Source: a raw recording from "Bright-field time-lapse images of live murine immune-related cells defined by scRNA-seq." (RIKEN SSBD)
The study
The depositors filmed single live mouse cells, then isolated each with an automated cell picker and profiled it by single-cell RNA sequencing, which gave its type. One set covers three cell lines (T cell, leukemia, hematopoietic progenitor), the other primary blood CD4+ T, CD8+ T and B cells.

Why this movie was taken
It is one recording of many in a collection pairing label-free movies with sequencing-defined cell types; it was not chosen for a particular event. The central cell was assigned to the hematopoietic progenitor line; the three lines were apparently imaged as a mixture (inferred from the file name). Greyscale bright field, 20x objective, one focal plane, no fluorescent marker; brightness is optical contrast and depends on focus. 30 frames, 1 min apart, 0 to 29 min. The field is 32 x 32 µm, enlarged 4x to 0.08 µm per pixel, with fixed contrast and no frames dropped or averaged. The crop appears re-centred on the cell in each frame, so travel cannot be read and other objects may shift; any other cell in view is of unknown type. No treatment or stimulus is recorded; medium, temperature and substrate are unknown.

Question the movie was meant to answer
What do the shape, outline and internal texture of a live cell of this type look like in bright field over about half an hour, and do they change?

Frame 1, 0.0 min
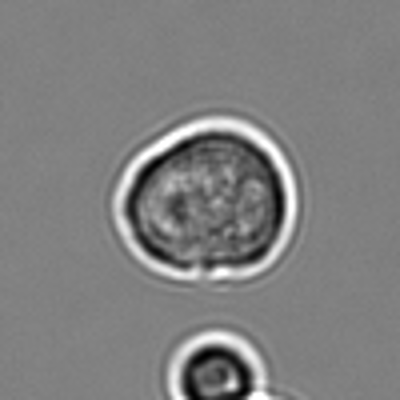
The subject is a single mouse cell, assigned by its transcriptome to a hematopoietic progenitor line. Lines of this kind typically grow as loosely attached or suspended cells, with a large nucleus, a fairly thin layer of cytoplasm rich in ribosomes and mitochondria, and an actomyosin cortex under the membrane. Cortical tension rounds the cell, while local actin assembly or weakening of the cortex pushes out ruffles, blebs or a uropod-like tail. With no stimulus recorded, the movie asks how much an individual cell reshapes itself and its contents in half an hour.

At the start the cell looks intact, its almost continuous refractile edge indicating a cytoplasm denser than the medium. It is about 13 by 11 µm, rounded but not spherical: one shoulder is flattened and the opposite side bulges, so cortical tension or adhesion is probably uneven. No lamellipodium or large bleb is visible. The interior is finely mottled, presumably by organelles and nuclear texture, but no nuclear boundary can be traced, so cell-cycle stage is unclear. On the side facing its neighbour, a small break interrupts the rim, perhaps a membrane fold, a tiny protrusion or an adhering particle. That neighbour, of unknown type, is only about 6 µm wide and strongly refractile, possibly a shrunken, dying cell.

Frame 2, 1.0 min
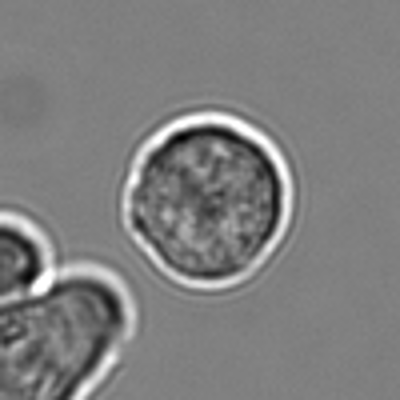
The progenitor cell now looks rounder, and its position relative to its neighbours has changed abruptly. The small refractile neighbour, recognisable by the bright contact point on its flank, has shifted by about 20 µm relative to the cell. It has swung round to another side, ending only about 4 µm farther away, with a larger cell pressed against it. The contact point still sits on the same side of the neighbour, so that pair has hardly turned. Something therefore moved quickly within a minute. Because crawling that fast usually needs a polarised front and tail, and neither is visible here, a loosely attached cell probably drifted or rolled. A tracking switch to another cell is also possible, so continuity is uncertain.

If this is the same cell, the flattened shoulder has relaxed and the long axis has shortened while the short axis lengthened. Its projected area is nearly unchanged, favouring redistributed cortical tension or a turned view over swelling or shrinkage. The rim break is gone from its earlier place; slight roughness on another flank might be the same feature, rotated. The interior mottling is wholly rearranged, as rolling or a change in focal level would cause, so it does not demonstrate organelle transport.

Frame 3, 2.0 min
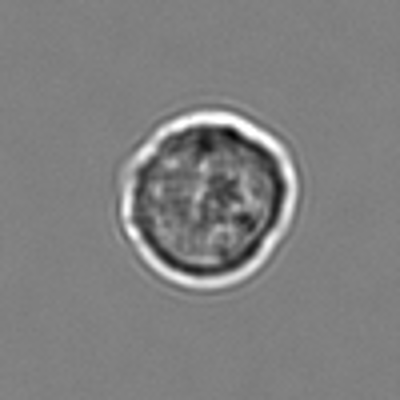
The progenitor cell and its neighbours have separated further: both cells seen beside it a minute ago are out of view, a relative displacement of at least about 11 µm. Fast amoeboid leukocytes can reach such speeds, but usually while polarised, and this cell still has no leading edge or tail. Passive drift or rolling of a weakly attached cell therefore remains the likelier explanation, though the neighbours may have done the moving and a tracking switch is still possible.

If it is the same cell, it keeps nearly the same projected area and an unbroken edge, so there is no sign of swelling, shrinkage or lysis. Its outline is less smooth, with low shoulders separated by shallow flattenings or dents. Uneven cortical tension or slight ruffling could produce these, as could a turned view; none is a discrete bleb. The mottling is again rearranged, with denser patches off-centre, which fits rotation but cannot be separated from organelle movement or a focal shift.

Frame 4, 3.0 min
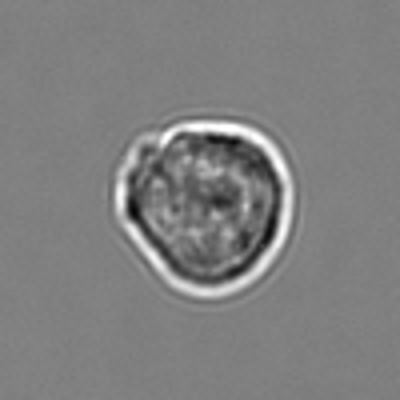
The progenitor cell is now locally reshaping its surface, pushing out a broad, low lobe about 5 µm along one flank. A sharp notch separates one end of the lobe from the cell body. It arises near the low shoulder with a weaker rim seen a minute ago, so that shoulder was probably its beginning. Several internal landmarks, including the dense patch near centre and another near the opposite edge, keep roughly their arrangement. That supports this being the same cell, and makes rolling a poorer explanation for this change than for the earlier ones.

The lobe's fainter, slightly uneven edge and textured interior suggest a thin, actin-driven ruffle or blunt pseudopod. A bleb, where pressure lifts membrane off a weakened cortex, remains possible, though young blebs are usually smoother and clearer. The adjoining flank has straightened while the far side has smoothed, as redistributed cortical tension could cause. Projected area is little changed, and one lobe does not establish polarity or crawling.

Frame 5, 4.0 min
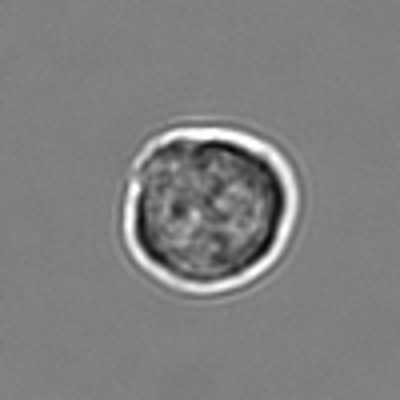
The progenitor cell has lost its lobe as a distinct protrusion within a minute, and that flank is again nearly continuous with the cell body. The notch is gone. What remains is a thinner rim about 3 µm long ending in a small gap, possibly a leftover membrane fold or thin cytoplasm where the lobe stood. Cortical actomyosin probably pulled it back, or the ruffle's actin disassembled. So short a life fits either a ruffle or a bleb, since in other cells blebs often retract within a minute or two, so it does not settle which this was.

The straightened flank beside the lobe has rounded out while another has flattened, and projected area is slightly smaller, partly because the lobe is gone. Continued shifts in cortical tension could explain this. The interior landmarks no longer match clearly, however, so the cell may also have turned and carried the lobe out of profile. The cell shows no lasting front or tail.

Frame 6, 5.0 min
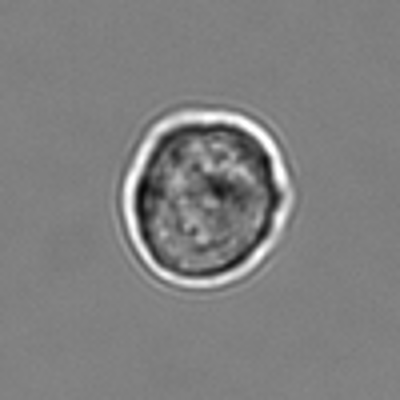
The progenitor cell now has a small, blunt point on one flank, roughly 3–4 µm wide at its base and about 1 µm high, while the thin rim and gap left on the opposite flank are gone. The point's edge is weaker than the rim around it and dense cytoplasm dips toward it, so it is probably a local outward tug or push: a small actin-driven protrusion, a membrane fold, or a short attachment to the substrate. Its tapered shape argues against a rounded bleb.

If the point is new, the cell is making brief surface deformations at changing sites, as an unpolarised cortex would. Alternatively, the old fold has been carried around by a turn of the whole cell; the mottling, again rearranged with a dense patch near the centre, allows this but does not prove it. The long axis has also shifted direction with little change in projected area, so swelling or shrinkage is unlikely. One small point does not make a front or tail.

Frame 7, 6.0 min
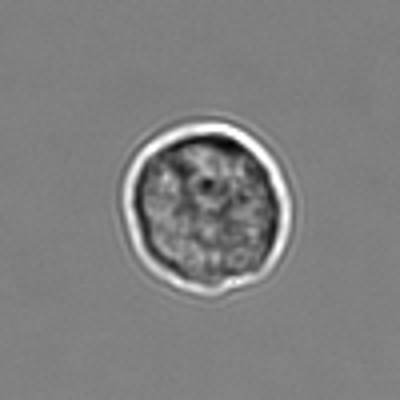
The progenitor cell has smoothed away the small point within a minute, and its edge is now disturbed about a quarter turn away. There, a low bulge some 4–5 µm wide ends in a shallow notch, and the adjoining edge is flattened. The dense inner border is weak along this stretch, so thin cytoplasm probably fills a small ruffle or folded membrane; a low bleb remains possible. The loss of the point within a minute makes a lasting substrate attachment there less likely.

The cell could be deforming at a new site, or carrying the old feature around. A simple turn in the plane of view fits poorly: the compact dense spot near the centre is not where such a turn would put the earlier dense patch. Tumbling out of plane remains possible, and could also explain the thicker dense crescent opposite the bulge. Projected area is little changed, and the edge disturbances have been brief, so the cell still appears intact and without lasting polarity.

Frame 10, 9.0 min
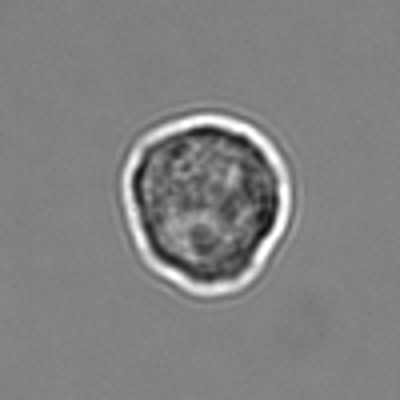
The progenitor cell has moved from small edge disturbances to reshaping its whole outline. The bulge and notch smoothed out within a minute while the rim became weak and uneven about a quarter turn away. That patch then largely smoothed over as the body became blunt-cornered, with straighter sides. Now shallow dents on two flanks set off a broad, blunt end about 7 µm wide, and the cell is slightly longer along that axis. Dense cytoplasm lines this end continuously, unlike the thin ruffle-like features earlier, so body contents fill it. Uneven actomyosin contraction probably draws in the flanks and pushes cytoplasm between them; a broad actin-driven pseudopod or a turned view remains possible.

A round, dense body about 2 µm across has come into view within a paler zone near the blunt end. It could be a nucleolus or a large vesicle; tumbling or focus may have revealed it. Projected area is about the same and the edge is intact, so swelling or lysis is unlikely. The blunt end is too new to establish polarity.

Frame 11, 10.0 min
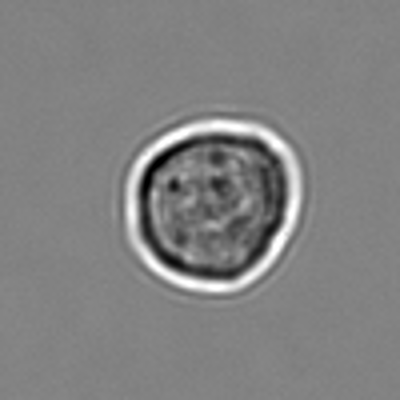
The progenitor cell has lost its blunt end as a distinct region within a minute and is now drawn out the other way. One of the two flanking dents has filled out into a smooth curve, while the flank opposite stays flattened, meeting the former end at a low corner. The cell has shortened by about 0.8 µm along its old long axis and widened by about 1 µm across it. It is thus smoother but no rounder overall. Projected area is about the same, so cytoplasm was probably redistributed as cortical tension eased on one side. The short-lived blunt end was therefore not a lasting front or tail.

The round body in the pale zone is no longer recognisable. Several compact dense spots about 1 µm across, probably granules, vesicles or nucleolar material, stand out elsewhere. A thicker dark border around most of the cell suggests a change of focal level, so these spots need not be new or transported. A short line about 1 µm inside one flank could be part of the nuclear edge, a membrane fold or a diffraction fringe.

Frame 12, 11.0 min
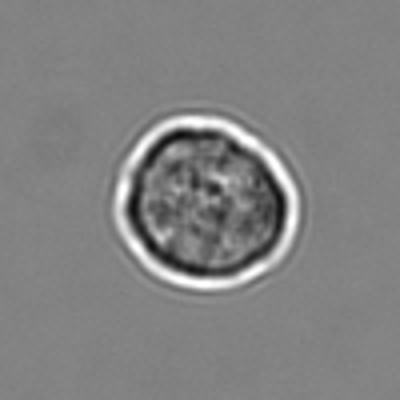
The progenitor cell is still shifting where its surface is drawn in. The flank that was flattened a minute ago has largely filled out, leaving only a slight flattening, and its low corner has rounded off. Meanwhile a shallow dent about 3 µm long has appeared roughly a quarter turn away, beside a broad shoulder. Local actomyosin contraction there, with relaxation at the old site, would produce this. A simple in-plane turn fits poorly, because the isolated dense spot and the line inside one flank are not where such a turn would carry them. Tumbling out of plane remains possible.

The cell is slightly longer along a new axis, with projected area about the same and the edge unbroken. A dense spot near the centre may have persisted, but the others no longer match. The line inside the flank is gone, so it was probably a fold or focal effect rather than a stable nuclear edge. There is still no lasting front or tail.

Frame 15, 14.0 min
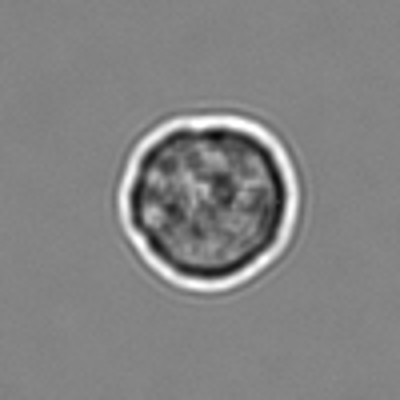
The progenitor cell first drew in one flank further, then relaxed to its roundest outline for several minutes. Within a minute the shallow dent beside the shoulder spread into a longer, flattened stretch nearer the blunt end, leaving a broad bulge packed with body contents. A minute later that flank was convex again and the bulge had gone. Probably actomyosin contracted along the flank and then let go, letting pressure and cortical tension redistribute the cytoplasm. A bright spot near the earlier central dense spot kept about its place through all this, which weakens tumbling as the explanation. It may be a vesicle or lipid droplet.

That spot can no longer be matched, and the mottling is rearranged, so the cell may have turned since or changed focal level. Only a slight flank indentation and a tiny edge notch remain. Projected area dipped slightly as the dark border thickened, then recovered, so lasting volume loss is unlikely. Again, no front or tail persisted.

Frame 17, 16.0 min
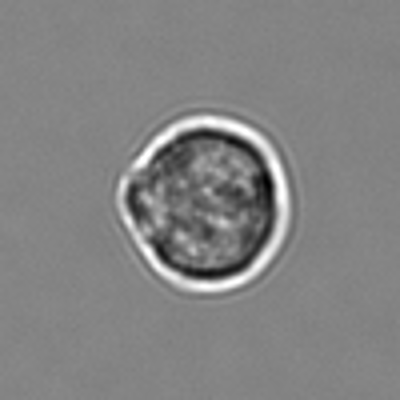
The progenitor cell has drawn in two nearly opposite flanks and then pushed out a blunt protrusion from a corner beside one of them. In the first minute one flank flattened and a shallow dent formed across the cell, probably through local actomyosin contraction. By the next minute the dent had filled out, but the flattened flank persisted and its corner had grown into a lobe about 6 µm wide at its base and 1–1.5 µm high. A notch marks one side of the lobe, and the other runs straight into the body.

The corner, the flattened flank and a dense patch of the far border lie in roughly the same relative places, which suggests active reshaping. The interior mottling cannot be matched between these two minutes, however, so tumbling is not excluded. The lobe's weaker rim suggests a thinner edge, while its mottled interior shows that some cytoplasm has entered. A blunt actin-driven pseudopod or ruffle is likely; a bleb filling with cytoplasm is possible. Projected area has fallen by about 7–8% as the lobe appeared, so the cell is not swelling; a tilt or focal change could account for the fall. The lobe is too new to establish a lasting front.

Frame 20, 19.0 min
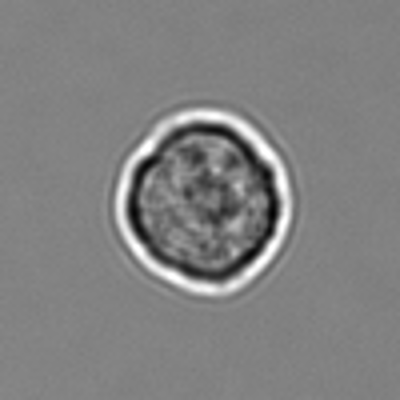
The progenitor cell has withdrawn its pseudopod-like lobe, rounded up, and then drawn in two facing flanks. The lobe was gone within a minute and a low corner stood on roughly the opposite side. A minute later that corner had largely rounded off beside a shallow dent. Actin disassembly and cortical contraction probably removed the lobe, although a turn could have hidden it.

In the last minute, two shallow dents have set off a broad cap about 9 µm wide, with a blunt corner at the far end. Dense cytoplasm lines both ends, so actomyosin is probably squeezing body contents along the axis rather than extending thin ruffles. An early cleavage furrow is unlikely: the dents are off-centre and shallow, and no chromosome plate or separating chromatin is discernible. The outline is about 9% larger in area than a minute ago, back to its size at 15 min. The rounded cell was small while its border was thick and dark, so a change in focal level or cell height explains this better than swelling. Dense central patches may be nuclear material, but cannot be followed reliably.

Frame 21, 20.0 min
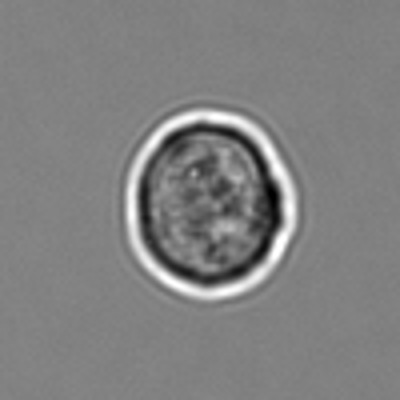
The progenitor cell has relaxed one of its two facing indentations and is now bulging beside the other. The relaxed flank is a smooth curve, so the broad cap is gone, while the opposite dent remains roughly in place. A second shallow dent has appeared farther along that flank, and the stretch between them stands out as a low bulge about 5–6 µm wide and under 1 µm high. A thick, dense border fills the bulge, suggesting body contents rather than a thin ruffle. Actomyosin probably contracts at its shoulders while the cortex between yields; a blunt actin-driven pseudopod is possible.

The persisting dent and a pale interior patch that keeps roughly its place favour local reshaping over a large turn, though other mottling has changed. Loss of the paired constriction further weakens the cleavage-furrow reading. The body is about 0.4 µm narrower and 0.5 µm longer with the same projected area. The larger outline reached a minute ago is thus kept, and matches earlier sizes, so it is no sign of progressive swelling.

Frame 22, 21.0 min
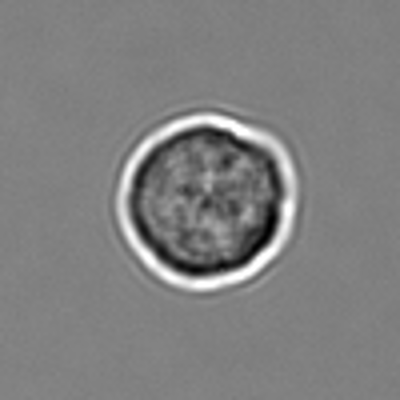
The progenitor cell has rounded up again, and seems to have turned slightly while a new dent opened. The long axis has shortened by roughly 1 µm while the body widened by a little less. Projected area falls only about 3%, so cortical tension probably evened out and redistributed the cytoplasm.

The thick dense border of the earlier bulge now lies about 25–30° farther round the edge. The coarse mottling is best matched by a turn of the same size and direction, and one of the old dents would be carried to a slight step now seen in the rim. A modest in-plane turn is therefore the likelier way the bulge left its place, flattening as it went; the match is only just better than chance.

That turn does not account for a sharper dent on the other side of the old site. Between it and the step lies a broad shoulder about 6–7 µm wide. Its dense border is weak, so it may be a thin, actin-driven ruffle rather than the body-filled bulge seen a minute ago. New contraction beside a yielding cortex would produce this; tumbling out of plane remains possible, as the bright vesicle-like spot cannot be matched.

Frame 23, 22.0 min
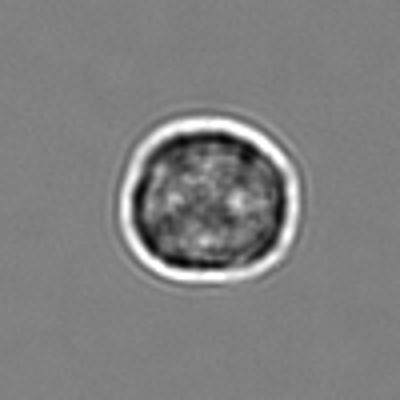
The progenitor cell has smoothed away its dent, shoulder and step within a minute and become a blunt oval. It is about 1 µm narrower across one axis and no longer along the other, but up to 0.4 µm wider along one oblique direction. Actomyosin probably tightened along the two facing, now flatter sides, displacing body contents towards the blunt corners between them. The projected area falls by only about 2–3%, within the variation that tilting or focus could cause, so there is no sign of volume loss.

The flank that carried the dent is now a nearly straight slope with a continuous border, which again fits a short-lived ruffle or contraction. A weaker, doubled border on roughly the opposite side may be a membrane fold. Three bright spots about 1 µm across, possibly vesicles or lipid droplets, stand out in rearranged mottling. Sharper contrast suggests that focus or tumbling revealed them, so they need not be new. The edge remains intact, without a front or tail.

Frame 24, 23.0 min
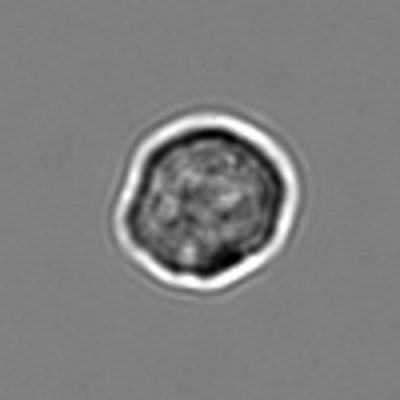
The progenitor cell has turned from a smooth oval into a blunt-cornered body within a minute, drawing in several stretches of its edge and bulging between them. A shallow dent now sits above a low shoulder on one flank. Around from it, two flattened stretches meet at a blunt corner, with a slight step beside it. Uneven actomyosin contraction probably pulls in the flattened stretches and pushes cytoplasm into the yielding cortex between them.

The three bright, vesicle-like spots keep roughly their triangular arrangement, and the mottling matches a minute ago with little or no turn, so local reshaping explains this better than tumbling. The spot nearest the corner has shifted about 1.5 µm, outward but mostly sideways along the edge, ending above the step. Local cytoplasmic flow or a small turn could have moved it. A dense patch about 2–3 µm long lies against one flattened stretch, near the earlier doubled border, and could be compressed cytoplasm or a thickened membrane fold.

The cell has widened by about 0.9 µm across its former short axis, while projected area changes by only about 1%, so contents were rearranged rather than gained or lost. The new corner does not establish polarity.

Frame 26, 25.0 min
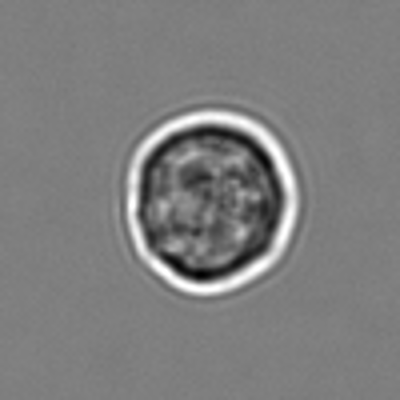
The progenitor cell has moved its contraction sites around its edge, then smoothed most of them into a blunt, slightly elongated outline. In the first minute the earlier flank dent and shoulder filled out. Shallow dents opened on two other stretches, setting off a broad cap about 10 µm wide with a thick dense border. Local actomyosin contraction probably squeezed body contents into that cap.

A minute later the cap and dents are gone. The cell is about 1 µm narrower across and hardly changed in length, so some cytoplasm may have moved out of plane. Two flattened flanks still converge on a blunt end, and that end and one flank keep roughly their places from two minutes ago. This favours continued local contraction over a simple turn, but is too brief to establish polarity.

The bright vesicle-like spots can no longer be matched, so tumbling or a focal change may contribute. A dense patch 2–3 µm long off-centre could be nuclear material. Projected area rose and fell slightly, without sustained swelling or shrinkage.

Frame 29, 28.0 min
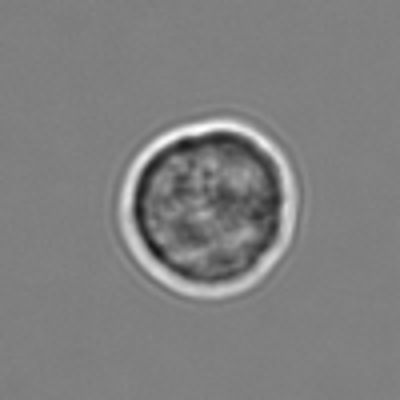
The progenitor cell has moved its drawn-in sites around its edge twice more, then rounded up. In the first minute the two converging flanks relaxed, and shallow dents opened on either side of the opposite end, setting off a cap about 7 µm wide. A minute later that cap had gone. A notch on one flank and a straightened stretch facing it now bounded a blunt end about 8 µm wide, lined with a thick dense border. Local actomyosin contraction probably squeezed body contents into each end in turn.

In the last minute this end filled out, as the cell shortened by up to 0.5 µm along that axis and widened slightly across it. Compared with 25 minutes it is about 0.3 µm shorter and similarly wider, with the same projected area, as evening cortical tension would produce. Only slight dents remain, two of them framing a low bulge 5–6 µm wide.

The dense off-centre patch, possibly nuclear, has faded with the mottling and border, suggesting a focal change or tumbling rather than chromatin change. The intact edge argues against lysis, and the switching ends against lasting polarity.

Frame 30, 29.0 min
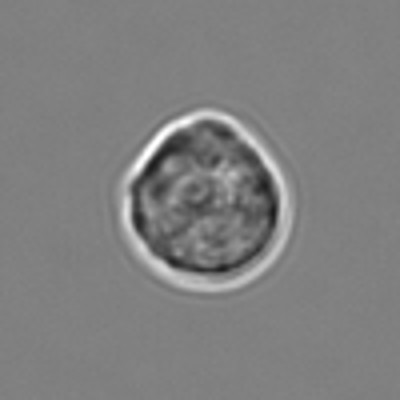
The progenitor cell has drawn two neighbouring flanks nearly straight within a minute, turning its rounded body into a blunt pear shape. They converge where the low bulge stood, and a slight dent persists beside it, favouring local reshaping over a simple turn. The cell is roughly 0.5 µm longer and slightly narrower, so actomyosin along both flanks probably squeezed cytoplasm towards the yielding cortex between them. The dense border is patchy at the tip, leaving actin-driven protrusion possible. One flank ends in a sharp corner with a weakened rim, perhaps a membrane fold or small ruffle.

A dense body ringed by a paler zone, about 2 µm across overall, now stands out near the centre. It could be a nucleolus or vesicle; altered focus or tumbling may have revealed it.

The taper resembles early polarisation, but comparable ends have vanished within minutes. Over the half hour the cell reshapes repeatedly, with an intact edge, no sustained swelling or shrinkage, and no evident division.

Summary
A hematopoietic progenitor of this kind keeps its rounded form through actomyosin tension in the cortex. Local contraction or actin assembly can then redistribute cytoplasm and push out part of the surface. This molecular account comes from other cells; no cytoskeletal marker was imaged here.

The cell began rounded with one flattened shoulder (0 min). Its neighbours shifted by about 20 µm relative to it within a minute and were out of view by 2 min, so drift, rolling or a tracking switch leaves its early identity uncertain. It then formed a lobe at 3 min, lost by 4 min, a small point at 5 min, lost by 6 min, and a blunt end at 9 min, lost by 10 min. It was nearly round around 14 min, formed another lobe at 16 min, and drew in two facing flanks at 19 min. Between 20 and 28 min, dents and broad caps appeared at changing sites and relaxed, usually within one or two minutes. A modest turn of the cell probably contributed at 21 min. It ended blunt and pear-shaped (29 min). Its edge stayed largely continuous, without sustained swelling, lysis, division or lasting polarity.

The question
The movie answers partly. This cell is rounded, about 11–13 µm across, with a refractile edge and finely mottled interior. Its outline clearly changes: compare the flattened shoulder at 0 min, the point at 5 min, the nearly round body at 14 min, the dent at 21 min and the taper at 29 min. Lobes at 3 and 16 min, both gone a minute later, show the speed. Most changes are small: axes shift by about 0.5–1 µm and dents are usually only 0.1–0.3 µm deep. Projected area stays between about 105 and 118 µm². Over the middle of the movie (10–27 min) it tends to be smallest when the rim contrast is strongest, so focus or cell height explains part of this. Texture also changes, and the mottling usually matches the next minute no better than chance. It holds its place best at 11–12 min. Tumbling and focus prevent most changes from being assigned to organelles or chromatin; the weaker, uneven border at 28–29 min is one such case. One cell cannot show what is typical of its type. Three others of this line in the collection carry larger lobes, one keeping a tail-like knob throughout its half hour, while a T-line cell also stays rounded with small, shifting bumps.

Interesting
1. The cell repeatedly deforms at changing sites without keeping a front (3–29 min). This could mean cortical contractility without stable polarity. In other work, unstimulated T lymphoblasts are round, whereas cultured CD34+ progenitors form a leading edge and uropod (PMC2794375), so this cell may simply be unpolarised for now. I am fairly confident of the reshaping, less of its cause. Imaging F-actin and myosin every few seconds, with and without blebbistatin or an Arp2/3 inhibitor, would test it. It would also separate ruffles from blebs, which can retract in 1–2 min (PMC4632591), too fast for these frames.

2. Some bulges seem filled with body contents (9, 20, 25 min), whereas others have weak, thin-looking borders (3, 6, 21 min). The cell may use both pressure-driven bulging and actin-driven ruffling. My confidence is low, because focus alters the border. Membrane and cytoplasmic dyes in fast 3D imaging would distinguish them.

3. A faint ring about 2 µm across, with a dense core of about 1 µm, lies near the centre at 29 min; a larger dense body, itself about 2 µm, was seen in a paler zone at 9 min. Either could be a nucleolus, which would suit a growing progenitor, or a vesicle. Their different sizes, and the change of focus at the end, make it doubtful that they are one structure. DNA and nucleolar labels would decide.

